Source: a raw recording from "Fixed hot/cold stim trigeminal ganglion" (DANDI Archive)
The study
Two-photon calcium imaging of larval zebrafish while flowing water is warmed and cooled in a fixed sequence. It targets the trigeminal ganglion, which holds the head's somatosensory neurons; the description also names the lateral hypothalamus.

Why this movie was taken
One of several planes per fish, each with its own run; not chosen for its content and may be uneventful. Fish 48, 6 days old, nac -/-; Elavl3-H2B:GCaMP6s (neuronal nuclei, brighter as calcium rises). Plane index 5, aimed at the trigeminal ganglion; neighbouring brain and ganglia may be included, and no structure is labelled. 'vglut' in the file name may mean a second label. Single grey panel, 0.434 µm per pixel, 0-1073 s, 198 frames, each averaging 5.4 s, so faster changes are blurred. Smoothed, fixed contrast, no motion or bleaching correction; sideways or depth shifts can mimic activity. Orientation may be rotated or mirrored. Water: 24.8 °C at 0 s, 19.5 at 81 s, 25.0 at 119 s, 29.9 at 171 s, 29.0 at 199 s, 33.0 at 222 s, about 32 until 316 s, 19.4 at 418 s, 18.3 at 500 s, 24.6 at 548 s, 25.2 at 624 s, 31.2 at 665 s, 31.8 at 736 s, 25.9 at 811 s, 24.4 at 871 s, 19.0 at 927 s, 18.4 at 973 s, 27.9 at 1027 s, 25.9 at 1055 s, 30.3 at 1073 s.

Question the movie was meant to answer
Does fluorescence of neurons in this plane change with water temperature, and if so, which cells and when?

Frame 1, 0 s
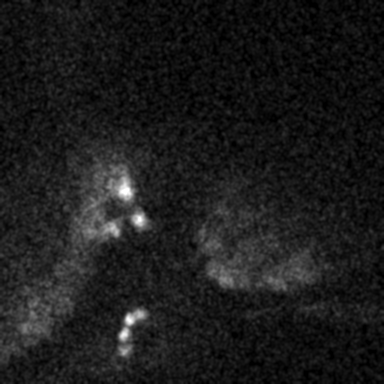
Trigeminal sensory neurons carry touch, chemical irritation and temperature from the larval head: their free endings branch through the skin, and their central axons enter the hindbrain. In other larval zebrafish work, some of these neurons become more active on warming and others on cooling, with thermosensitive TRP channels contributing to heat detection. Here the H2B-anchored GCaMP6s reports calcium inside neuronal nuclei, a slow readout of firing that outlasts the spikes themselves. The experiment will swing the water between about 18 and 33 °C and ask which neurons follow.

At the start the water is 24.8 °C, so this is a baseline near neutral. A few compact nuclei are already bright: two or three at the edge of a dim, oblique band of tissue, and a short chain of about four set apart from it. The band is probably brain. The separate curved mass, faintly glowing, is the better candidate for the ganglion itself: neighbouring planes of this fish show it as a discrete, densely packed cluster outside the brain. Nothing labels any of these cells as trigeminal. A single frame cannot tell ongoing firing from high reporter expression, or from a second label if one is present; only changes across the temperature steps can suggest activity.

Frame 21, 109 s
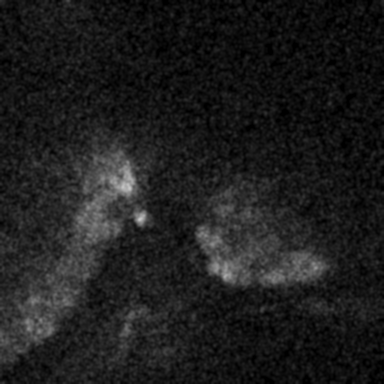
The most striking change is in the chain of about four nuclei. They brighten as the water cools from 24.8 °C to 19.5 °C, especially at the upper end, and are still near the display ceiling at 82 s, the coldest moment. They lose half their signal by 87 s and are almost gone by 93 s, when rewarming has brought the water only to about 22 °C. That is what cold-driven neurons would do if cooling sustained their firing and the turn to warming silenced them, as happens in mammalian cold receptors (PMC4591370). High reporter expression or a static label alone would not explain the loss. The curved mass and band keep their outlines and fine texture through the collapse, so a general loss of focus is unlikely, although the fall is fast for nuclear calcium. A weak return at 98-104 s, already near 24 °C, is gone by 109 s and does not fit simple cold drive.

The isolated nucleus beside the band behaves differently: it fades through cooling to a minimum around 87-93 s and partly recovers by 109 s, as a warm-preferring neuron might. A neighbour on the band's edge fades within 16 s, perhaps a response to imaging onset. One temperature cycle cannot yet settle any of these preferences.

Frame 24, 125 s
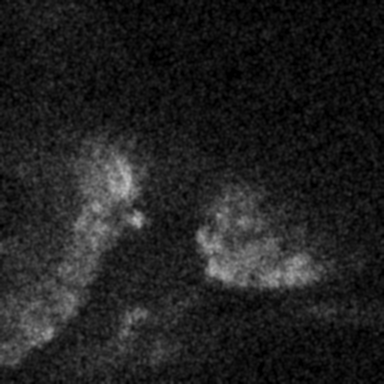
As the water reaches and holds about 25 °C, the curved mass of packed neurons brightens across its interior, by roughly half. Nuclei also appear in its upper part, which was almost featureless at 109 s. Warm-driven calcium entry into many neurons could do this, but a depth shift explains it better: the oblique band brightens at the same time and its texture changes, the far tip of the mass recedes, and its inner edge is redrawn. Warming probably moves the fish or its mounting gel, bringing different nuclei into the plane with some delay.

The isolated nucleus beside the band dims slightly instead of continuing its recovery, shifts toward the band and gains a faint neighbour, so its warm preference is now weaker. The chain stays mostly dim, with only a slight return at its upper end by 125 s. The surroundings are rearranged only after 109 s, whereas the chain collapsed by 93 s with them intact, so this movement does not explain that first loss. Return of these patterns at the next cooling would be the better test.

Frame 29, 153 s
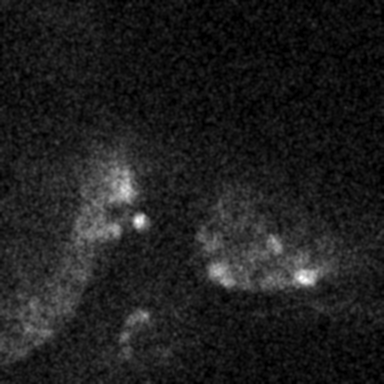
A few individual neurons in the curved mass flare together as the water passes 27 °C, the best candidates so far for a warm response. The mass dims diffusely until 147 s; then, within one frame, a nucleus or tight pair near its far tip brightens strongly, with weaker rises in an interior nucleus and at the opposite lower corner. Selective brightening while neighbours stay dim, within a largely preserved outline, fits calcium entry after a burst of firing shared by separate cells, perhaps once a warm threshold is crossed or through a shared input such as the larva's own movement. One frame cannot exclude a depth shift.

The isolated nucleus beside the band brightens steadily from 131 s, about 10 s before the water leaves 24.6 °C, so this rise begins as late recovery from cold, or as drift, and only then continues with warming. A nucleus on the adjacent band edge emerges by 153 s. The chain fades further to 142 s, then reappears faintly at 147 s during warming. A rise this small, about a third of its cold level, weighs only slightly against the cold-driven reading, and it may mean the plane is drifting back.

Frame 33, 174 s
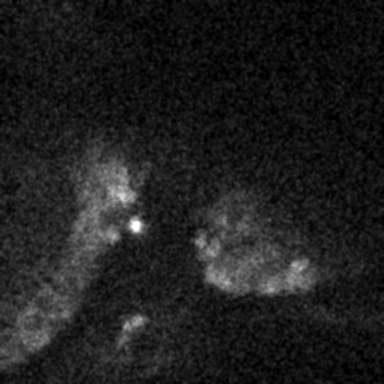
The chain of about four nuclei flares together within one frame, at 158 s near 28 °C, then fades over the next 16 s. A shared burst of firing followed by slow calcium clearance from the nuclei would look like this. But the chain was also bright during cooling, so temperature alone does not seem to drive it; movement or another shared input might. Its nuclei also turn from a blur into distinct bodies and smear again by 174 s, so a depth shift could contribute.

The nucleus near the curved mass's far tip loses its brightness as the chain flares, and the interior nucleus dims with it. Such a brief appearance suits a short burst or passing tissue movement better than a sustained warm response, which weakens my earlier reading.

The isolated nucleus stays bright up to about 30 °C while its band-edge neighbour, which had peaked with the chain's flare, dims again, so it remains the best warm-preferring candidate. The mass's inner-edge and upper nuclei emerge gradually as the band's texture changes, probably at least partly from slow drift.

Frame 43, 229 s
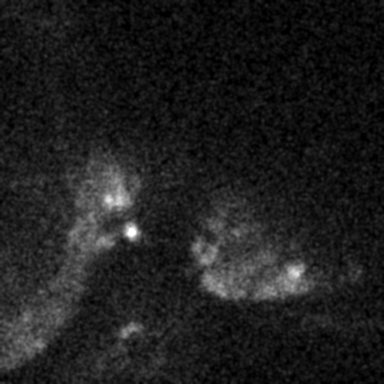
The isolated nucleus beside the band keeps its calcium signal high as the water holds near 29-30 °C and then climbs to about 33 °C. This is what a tonically firing warm-sensitive neuron would do, and it strengthens that candidate. A static bright nucleus that drift has brought into better focus remains possible until the water cools.

The chain and the far-tip nucleus of the curved mass again change in opposite directions. The chain almost vanishes at 185 s while the tip nucleus brightens; the chain then rebuilds to a peak at 218 s as the tip dims, and both reverse by 229 s. The lower band-edge nucleus also fades and reappears with the chain. Such seesaw changes in separate cells, with the whole field shifting slightly, probably reflect tilt or depth movement, so my shared-burst reading of the chain is weaker.

A pair of nuclei higher in the band brightens from 212 s during the climb and persists at 229 s, making them tentative warm-responsive candidates.

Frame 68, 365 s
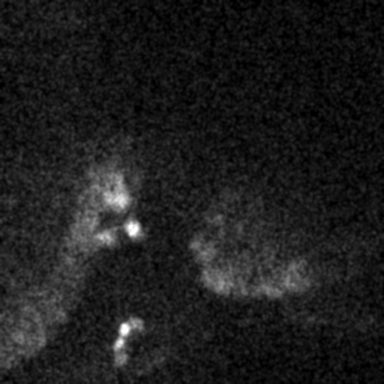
The chain's neurons raise their calcium signal as the water cools from about 32 °C to 26.4 °C at 365 s. Two middle nuclei now outshine the upper end, which barely changes, so the rise differs between neighbours. That fits cooling-evoked firing in particular cells and partly revives my cold-driven reading. However, the chain had already recovered from near-disappearance at 240-251 s to a clear outline by 272-294 s at steady heat, so tilt or depth drift may still explain part of it.

Earlier, at 234 s in the hottest water, the curved mass's interior nucleus and lower corner flare together for a single frame with its far tip, the same set as at 153 s, while their neighbours and the mass's outline hardly change. A repeat at about 32.6 °C fits a burst shared by these neurons, through heat or another common input such as a struggle, rather than one fixed warming threshold.

The isolated nucleus stays bright through the plateau and shows no clear drop by 365 s. The water is still above 26 °C and this cell's signal trails temperature by several frames, so its warm preference is not contradicted. The band pair also persists. The curved mass dims gradually during steady heat, including its far-tip nucleus; adaptation or loss of focus could both produce this.

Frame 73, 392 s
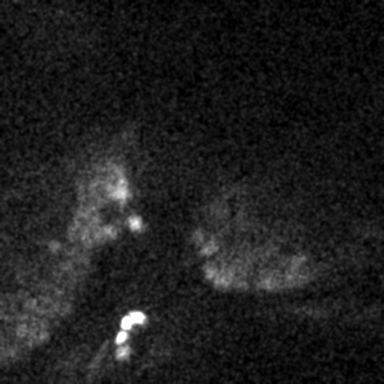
The chain's neurons now carry their strongest calcium signal so far as the water cools, from roughly 26 to 23 °C if the fall is steady. The upper-end nucleus, faint at 365 s, brightens within one frame at 370 s and stays bright, while the middle nuclei intensify and the lowest rises modestly by 392 s. This staggered, sustained rise fits cold-activated neurons recruited at different thresholds, with calcium accumulating in their nuclei as firing continues. The upper end was therefore delayed, not unresponsive as it seemed at 365 s. It also led the first cooling response, so the cold-driven reading gains weight, although the earlier flares during warming remain unexplained.

The isolated nucleus dims gradually, a belated fall that modestly revives its warm preference; its band-edge neighbour fades too. The whole field slides slightly, and a faint nucleus beside the band and a thin streak by the chain emerge, so some depth drift probably contributes. The curved mass shows no comparable surge.

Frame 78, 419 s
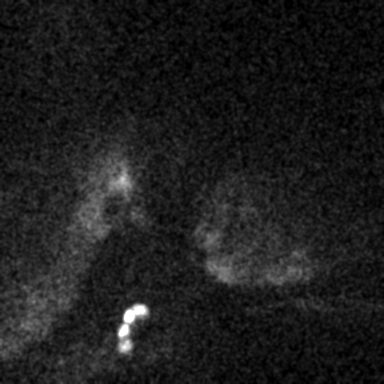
The isolated neuron beside the band loses nearly all its nuclear calcium signal as the water falls to about 19 °C. It dims stepwise from 392 s and is only a faint smudge by 414-419 s. A warm-driven cell that stops firing would fade like this as calcium clears from its nucleus, and this cell also faded during the first cooling. Its warm preference therefore regains weight over fixed high expression. Its band-edge neighbour disappears too, within the first frame or two.

The chain's neurons stay strongly bright, and the lowest one brightens slightly by 419 s. That fits sustained cold-driven firing, although the upper nuclei are near the display ceiling, so small rises or adaptation would be hidden.

These opposite changes match opposite temperature preferences, but the field keeps sliding, the thin streak fades and the band's texture smooths. Tilt could still dim one group while the chain stays in focus. The curved mass largely keeps its outline and shows no clear cold response. Reversal on rewarming is the next test.

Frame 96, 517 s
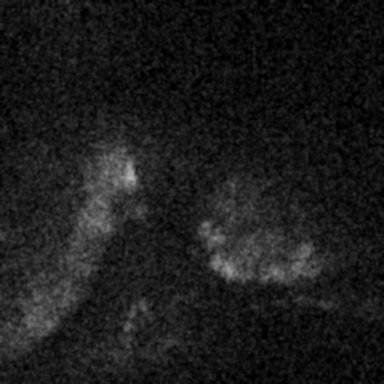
The chain's neurons show what looks like cold-driven firing that adapts and then shuts off as rewarming begins. Their nuclear calcium signal falls between about 436 and 468 s although the water remains near 19 °C, as if firing weakens once the steep cooling ends. It partly recovers by 496-501 s, at the 18.3 °C minimum, then halves by 507 s, at only 18.7 °C, and is a faint outline by 517 s, at about 20 °C. This repeats the loss that began within a frame of the first cold minimum, while the water was still cold, so the cells seem to respond to the direction of change as well as absolute temperature. Mammalian cold receptors behave this way, firing more as temperature falls and going silent when it rises (PMC4591370).

The band and curved mass keep both their position and their fine texture through the collapse, which favours silencing over displacement. A local tilt at the chain alone remains possible, the fall is fast for nuclear calcium, and the earlier flares during warming are still unexplained.

The isolated neuron beside the band stays a faint smudge throughout, consistent with a warm-preferring cell kept quiet by cold; further warming should restore it.

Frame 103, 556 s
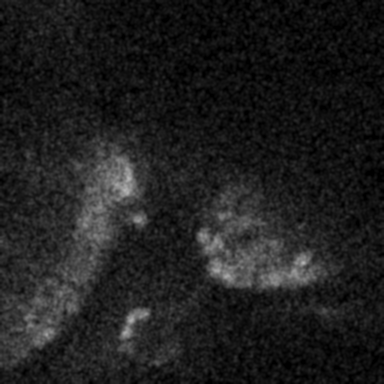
The chain's neurons regain part of their nuclear signal near the end of rewarming, which does not fit simple cold drive. They are almost invisible at 523-545 s, then reappear as a sharp row within one frame at 550 s, at about 24.6 °C, and brighten further by 556 s to roughly half their cold level. Firing released as warming slows could produce this rebound. However, nuclei in the curved mass sharpen over the same frames, a dark gap opens inside it, and the field has slid by about 2 µm since 523 s, so return to focus is at least as likely. The loss at 517 s is different: it came before this slide, with the surroundings intact, so silencing remains the better reading there. A brief partial return late in the first rewarming, at 98-104 s, shows that the rebound may repeat.

The isolated neuron beside the band recovers as predicted for a warm-preferring cell. Its smudge becomes a compact nucleus around 534 s, wavers, and is clearly brighter by 550-556 s. This partly supports its warm preference, although the later sharpening coincides with the refocusing.

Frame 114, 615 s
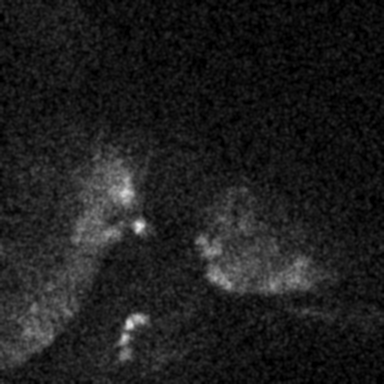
The chain's neurons switch off and on repeatedly while the water stays near 25 °C (24.6 °C at 548 s, 25.1 °C at 615 s), so temperature cannot be their only driver. They wink out at 561 s, return at 566-572 s, almost vanish from 577 to 605 s, and come back at 610-615 s as four distinct bright nuclei. Spontaneous bursting or a shared input, such as touch or self-movement, could synchronise them. When they return, the band and curved mass neither shift nor change texture, so any loss of focus would have to be local to the chain. A second driver adds to their response to cooling and rewarming rather than replacing it.

The isolated neuron beside the band brightens steadily to a sharp, strong peak without a matching temperature rise. Delayed calcium build-up after rewarming is possible, but this cell was dimmer near 25 °C at 125 s, and a nucleus in the same place in a neighbouring plane, recorded separately, stays dim through this period. Meanwhile the mass dims, especially in its interior, and a gap and an edge nucleus emerge in the band beside the cell, so slow depth drift probably contributes to this rise.

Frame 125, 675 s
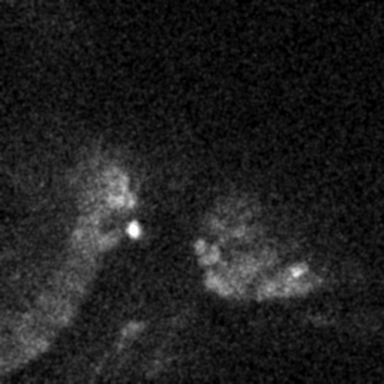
A set of neurons in the curved mass fires in brief, shared bursts during warming. At 643 s, near 28 °C, a far-tip nucleus, an interior nucleus and, more weakly, the opposite lower corner brighten together for about one frame, closely repeating the pattern at 153 s near 27 °C, so I dismissed a warm response there too readily. The set is quiet by 654 s and flares again at 659 s, near 30.6 °C, while neighbouring nuclei stay the same. A second nucleus slightly higher at the tip behaves differently: it builds from 654 s to a strong peak at 664 s and dims by 675 s, although the water is still near 31 °C. That fits warm-evoked firing that adapts. The shared one-frame flares could be direct heat responses or sensory firing during heat-provoked struggles, which the movie does not record.

The isolated neuron beside the band climbs to the display ceiling, supporting its warm preference, although it was already bright near 25 °C. The chain fades by 637 s, returns at 643 s, peaks at 648 s and nearly vanishes by 675 s, again flaring one frame after the first tip burst as at 158 s. The field has shifted and faint streaks emerge beside the chain, so repeatable thermal movement could still mimic that response.

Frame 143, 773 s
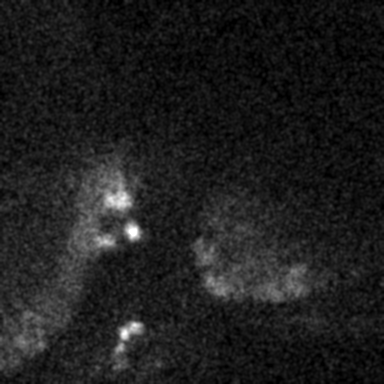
The chain's neurons regain a strong calcium signal as cooling begins. They stay faint at 31-32 °C, rise modestly at 741 s, dip at 757 s, then brighten sharply by 773 s, at about 29.5 °C. This repeats the recovery late in the second warm phase and modestly revives a cooling response, but the wavering start and the loss of nearby streaks leave refocusing plausible.

The curved mass's interior nucleus and lower corner flare again in a single frame at 681 s, with only weaker echoes at 703 and 730 s, so these shared bursts continue in steady heat and do not need rising temperature. The far-tip nucleus brightens again at 681-686 s and stays bright through 692 s, so its decline is slower than I suggested at 675 s. It then fades while the water is still hot, as an adapting warm-responsive neuron would. The rest of the mass dims too, however, so some depth drift probably contributes.

The isolated neuron beside the band stays strongly bright, consistent with sustained warm-driven firing; last time it faded only after much further cooling. The band pair and lower band-edge nucleus become more distinct during steady heat, through delayed calcium build-up or better focus.

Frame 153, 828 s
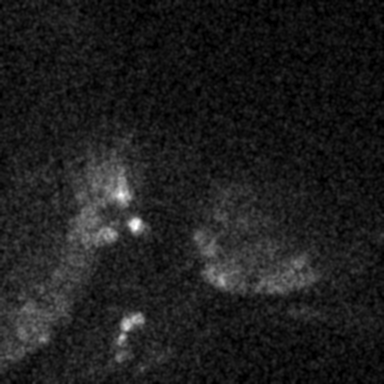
The chain's neurons do not follow the steady cooling. Their signal falls by 784-790 s, rebuilds from 801 s to a peak at 812 s near 26 °C, then slips again by 828 s. Intermittent shared firing could produce this, but the nuclei also blur and sharpen as the field slides gradually, so wavering focus is at least as likely. The bright chain at 773 s was therefore weaker evidence for a cooling response than I suggested.

The isolated neuron beside the band stays bright, dimming only modestly from about 812 s. An early loss of warm drive, partly masked by slow nuclear calcium clearance, would fit; the stronger test is further cooling, when it almost vanished last time. The band pair narrows toward a single nucleus as one member fades, and the lower band-edge nucleus softens. Both could be losing warm-driven calcium, but the changing band texture suggests drift contributes. The curved mass keeps its outline and shows no clear cooling response.

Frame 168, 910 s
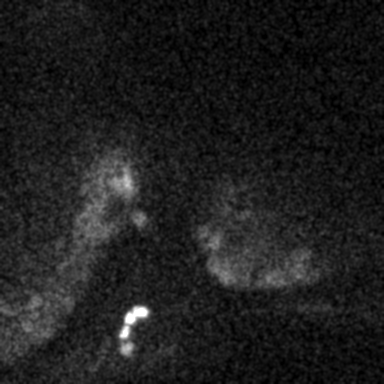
The same two opposite responses to deep cooling return, which is the strongest evidence so far for a temperature effect in this plane. The isolated neuron beside the band stays bright to 24.4 °C at 871 s, dims by about a quarter by 893 s, then falls sharply to a faint nucleus by 910 s, near 20.6 °C. It faded over a similar range last time, as expected if warm-driven firing stops and nuclear calcium clears. The lower band-edge nucleus also merges into the band, and the bright nucleus above it softens.

The chain's neurons brighten gradually from 839 s, with a brief dip at the upper end at 882 s, and are at the display ceiling by 910 s, again resembling sustained cold-evoked firing, although cold drive cannot explain their flares near 25-29 °C. The curved mass shows no comparable surge. The field slides by about 2 µm over this interval, so repeatable thermal tilt could still contribute to both changes, but the mass keeps its texture.

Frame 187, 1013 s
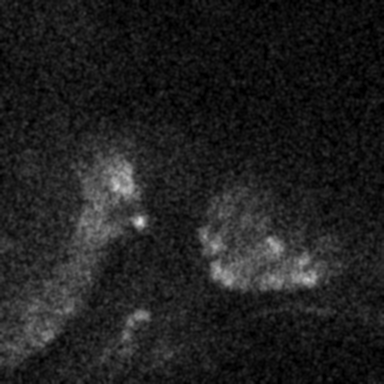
The chain's neurons are silenced at the start of rewarming for a third time. Their signal wavers in cold water, dipping at 942-959 s, upper end first, as adapting cold-evoked firing might. It then rebounds nearly to the ceiling at 970 s, near the 18.4 °C minimum, halves by 980 s, at 19.3 °C, and is almost gone by 986 s. As after the first two minima, the loss begins within about a frame of the turn to warming, while the band and curved mass keep their position and texture, which fits cold receptors that stop firing when temperature rises. A weak return from 1008 s, already near 27 °C, does not fit simple cold drive and again allows some thermal tilt.

Warming also brings back the candidate warm responses. The isolated neuron beside the band fades to a smudge by 942 s and stays quiet through 997 s, then regains a compact, bright nucleus by 1013 s, at 27.3 °C. In the same frame the curved mass's interior nucleus and far-tip nuclei flare, with the lower corner brighter too. This is close to the temperature of the first flares in the earlier warmings (about 27 and 28 °C), which suggests a warm threshold for the first burst of each warming. The mass's inner edge and the band brighten over these frames, so refocusing probably contributes.

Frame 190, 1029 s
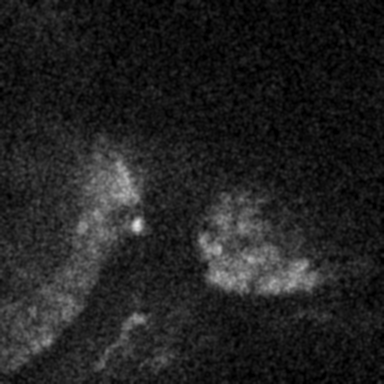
The isolated neuron beside the band keeps its calcium signal high as the water warms to nearly 28 °C, and looks slightly brighter and more compact by 1029 s. Sustained warm-driven firing would do this, so the third cycle still supports its warm preference.

The curved mass's neurons are harder to read. The interior nucleus that stood out at 1013 s sinks back within one frame, as this set did after each earlier flare, so it fits another brief burst. That is fast for nuclear calcium, which usually clears more gradually. From 1019 s, however, the whole mass and the band brighten together, nuclei in the upper part emerge and the far-tip nuclei blend into a diffuse glow, while the field slides by several micrometres. The mass now looks most like the neighbouring plane, so different cells have probably entered the plane.

The chain's neurons do not continue their return. After a small rise at 1019 s they dim, and a thin, continuous streak extends from them by 1029 s. A beaded streak lies in just this place in the neighbouring plane, again implying a depth change. Nuclear GCaMP should not fill a fibre, so the streak is probably another label, autofluorescence or flattened nuclei, and the chain's own identity as neurons is less certain.

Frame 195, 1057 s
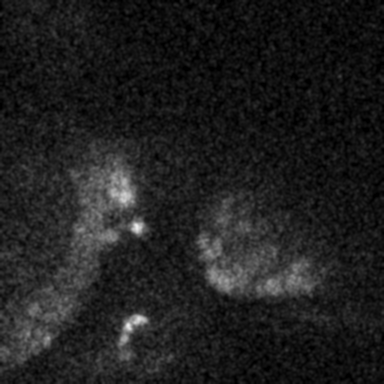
The chain's neurons raise their nuclear calcium signal progressively while the water slips back from 27.9 to 25.9 °C. Their dim bodies brighten from 1040 s and by 1051-1057 s form a strong row, with the lowest nucleus fainter. A mild cooling response could build up this way. However, the streak running from the chain is lost by 1035 s, before most of the rise, so a returning focal plane is at least as likely.

The curved mass dims gradually, especially its upper part, while its inner-edge nuclei stay clear. A band-edge nucleus also emerges beside the isolated neuron by 1057 s. Much the same arrangement appeared around 615 s, also near 25 °C after warming, which suggests that repeatable thermal movement brings the same cells back into view.

The isolated neuron stays bright despite the 2 °C drop. Slow calcium clearance or continued warm-driven firing fits, since in earlier cycles it faded only with deeper cooling.

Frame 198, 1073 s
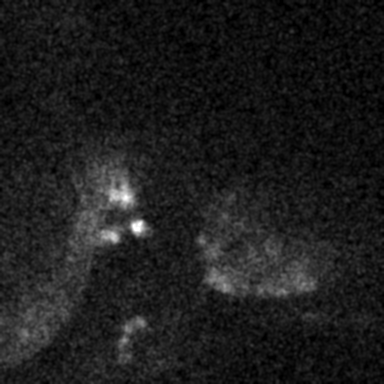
Renewed warming from 25.9 to 30.3 °C again raises the isolated neuron's nuclear calcium signal, step by step to near its plateau level. Its lower band-edge neighbour brightens steadily too, and the band pair regains its second member by 1073 s. Shared warm-driven firing fits, especially as the surrounding band dims, so the lower neighbour's emergence at 1057 s may have been more than the thermal movement I favoured. Different depths coming into focus could still contribute.

The chain's neurons stay bright at 1062 s, weaken by 1068 s and drop to a faint row by 1073 s. This is a fourth loss as warming sets in, as cold-activated cells would show, though it comes later after the turn than in the three deep coolings. The curved mass dims and smooths without its far-tip flare. Only the last one or two frames lie above 28 °C, so this absence weighs little against its warm response.

Overall, the isolated neuron is the best warm-responsive candidate, fading in all three coolings. The chain is a probable cold-responsive group, lost promptly at each of the three deep rewarmings, but with extra flares that temperature does not explain.

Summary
Trigeminal neurons relay skin temperature from the larval head to the hindbrain. Nuclear GCaMP6s reports their firing slowly, as calcium enters and later clears from the nucleus. No cell here is labelled as trigeminal; the curved mass is probably the ganglion.

The isolated neuron beside the oblique band faded during the first cooling, brightened from 131 s and stayed bright through the first hot plateau. It lost most of its signal by 419 s near 19 °C, recovered at 534-556 s and reached the display ceiling by 675 s. It stayed bright to 871 s, fell by 910-942 s, and returned by 1013 s. A warm-driven neuron would follow this course.

The chain's neurons brightened in each cooling and collapsed within about two or three frames of each deep rewarming's start (82-93, 501-517, 975-986 s), with the surrounding tissue unchanged. They also flared during warming (158, 648 s) and switched off and on near 25 °C (561-615 s). A set of neurons in the curved mass flared together for single frames in warm water (153, 234, 643, 659, 681, 1013 s). The whole field slid by up to about 9 µm, trailing the water temperature by roughly 20 s, and nuclei entered and left focus.

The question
Yes for a few cells, with caution. The isolated neuron is the best warm candidate: bright when warm (229, 675, 1073 s), nearly lost in deep cold (419, 942 s). A nucleus in the same place in a neighbouring plane shows the same preference. Its neighbours on the band are weaker warm candidates (229, 1073 s). The chain is a probable cold-responsive group that also senses the direction of change, as mammalian cold receptors do (PMC4591370), but its other flares rule out simple cold tuning. The mass's flares first appear in each warming near 27-28 °C. The diffuse brightening of the mass (125, 577, 1029 s) is probably a depth shift, since the band brightens with it and the mass comes to resemble the neighbouring plane. Depth shift remains an alternative for the single cells too.

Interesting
The chain's neurons go silent as soon as cold water starts to warm, before the tissue moves much. Between about 21 and 28 °C they are far brighter during cooling than during warming. Moderate confidence in a direction-sensitive cold response; their identity is uncertain, because a streak lies beside them. Small warm and cool steps from one cold baseline, with volumetric imaging, would test it. Their switching near 25 °C (561-615 s) suggests a second shared input; tail tracking and depth stacks would test that.

The curved mass's interior, lower-corner and far-tip neurons flare together for about one frame in warm water. In a neighbouring plane the same pattern also appeared once in cold, at 414-419 s, so heat is not the only trigger. They may share sensory input from struggling that heat provokes. Moderate confidence in a shared burst, low in its cause; tail tracking before and after paralysis would test it.

The isolated neuron seems to remember recent temperature: near 25 °C it is dim after cold (125, 556 s) but bright after heat (828, 871 s). This could be slow calcium clearance, hysteresis in thermal firing, or drift that lags temperature. Its build-up by 615 s, also after cold, was absent in the neighbouring plane, which favours drift there. Low confidence; slow ramps both ways, with a static second nuclear label, would test it.

